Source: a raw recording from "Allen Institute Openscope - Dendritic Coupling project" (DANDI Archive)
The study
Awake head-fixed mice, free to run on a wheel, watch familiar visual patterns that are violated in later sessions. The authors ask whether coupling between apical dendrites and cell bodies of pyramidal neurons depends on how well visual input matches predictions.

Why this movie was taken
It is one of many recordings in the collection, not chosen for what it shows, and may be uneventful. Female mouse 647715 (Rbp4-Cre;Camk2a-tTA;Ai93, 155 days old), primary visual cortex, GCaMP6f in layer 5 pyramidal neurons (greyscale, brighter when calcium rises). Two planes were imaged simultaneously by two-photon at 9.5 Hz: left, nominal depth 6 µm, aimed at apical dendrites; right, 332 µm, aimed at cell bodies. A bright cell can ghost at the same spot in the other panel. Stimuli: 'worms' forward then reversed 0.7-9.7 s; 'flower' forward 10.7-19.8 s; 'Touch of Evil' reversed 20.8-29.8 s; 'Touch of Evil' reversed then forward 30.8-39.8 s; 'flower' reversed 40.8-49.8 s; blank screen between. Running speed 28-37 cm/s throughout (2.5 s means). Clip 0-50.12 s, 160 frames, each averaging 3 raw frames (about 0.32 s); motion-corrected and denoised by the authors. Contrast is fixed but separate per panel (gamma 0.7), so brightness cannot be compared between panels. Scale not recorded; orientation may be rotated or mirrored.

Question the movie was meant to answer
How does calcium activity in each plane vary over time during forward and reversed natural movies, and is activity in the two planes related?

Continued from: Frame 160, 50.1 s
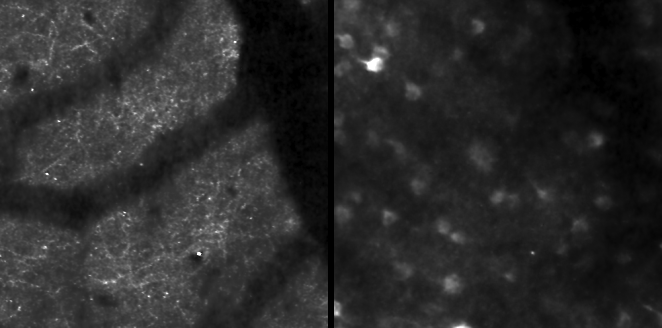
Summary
Layer 5 pyramidal neurons receive input through dendrites near their somata and through distant apical tufts; spikes and dendritic calcium events can link the two. Here somata mostly fired sparsely and in turn, rising within a frame or two and typically losing half their signal in about 0.6 s. Tufts were active in brief bouts on selected branches while the surrounding mesh barely changed. The first was already under way at 0 s, before any movie. Others came at 2.8, 7.9-8.2, 8.5, 19.2-19.5, 22.4-22.7, 32.5-32.8, 38.5-38.8, 42.2, 43.2, 43.5-43.8 and 45.4 s, with three successive bouts on one pair of branches at 26.2, 27.4 and 28.4 s.

Some branch sets fired again with the same soma: two branches across a vessel with one lobe of a two-lobed profile, and the branches of 0 and 8.2 s with one hazy soma. Strong bursts at 13.2, 16.7, 24.0, 39.7 and 48.2-49.8 s had no clear tuft partner. No population-wide burst marked the presumed reversals, though about nine of some forty somata were raised together at 6.0-6.3 s and several at 41.6 s. Dendritic spikes or back-propagating firing probably produced the tuft events; calcium imaging alone cannot separate them.

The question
The movie answers this partly. Its first part is clear: somatic activity is sparse and staggered, and tuft activity is brief, branch-selective and rarer among visible events. Both occur during forward and reversed movies, and neither direction shows an obvious, consistent difference.

The planes are related at least in some cells. Over the whole movie one lobe and its two branches correlate at 0.82-0.85, above every time-shifted comparison made across all sampled somata. The hazy soma and its branches reach 0.8-0.9, from two shared events. Most other tuft events happened once with several somata active, so they cannot be paired, and many somatic bursts had no tuft partner in view. In other work, nearly all tuft events in visual cortex layer 5 cells also appear in the soma, while about 40% of somatic events fade before the tuft [PMC6974354], which fits this asymmetry. No dendrite is traced between planes, and repeats are too few to separate direction from content or chance. The movie cannot test dependence on prediction.

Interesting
1. One lobe of the two-lobed profile and two branches across a vessel rose together at 26.2, 27.4, 28.4, 38.5 and 43.8 s, and weakly at 47.9 s. In a recording of this field four days earlier, the spot in the tuft plane best correlated with the matching soma lies on the matching stretch of one of these branches. I am confident that they share a neuron. Tracing its apical trunk would prove it.

2. Coupling in that cell looks graded: moderate rises at 41.9 and 47.9 s moved the branches little. Likewise the hazy soma rose to under half its 8.2 s level at 47.3-47.6 s and its branches stayed dark. Weak bursts may fail to invade the tuft. My confidence is moderate, because GCaMP6f may miss small dendritic signals. Recording somatic spikes alongside tuft imaging would test it.

3. One member of a close pair burst at 13.2, 28.1 and 39.7 s, during different movies, brightening its process while its partner stayed comparatively steady. Adjacent cells may receive different inputs or differ in excitability. The independence is fairly certain, its cause unknown. Many repeats, plus paired recordings, would help.

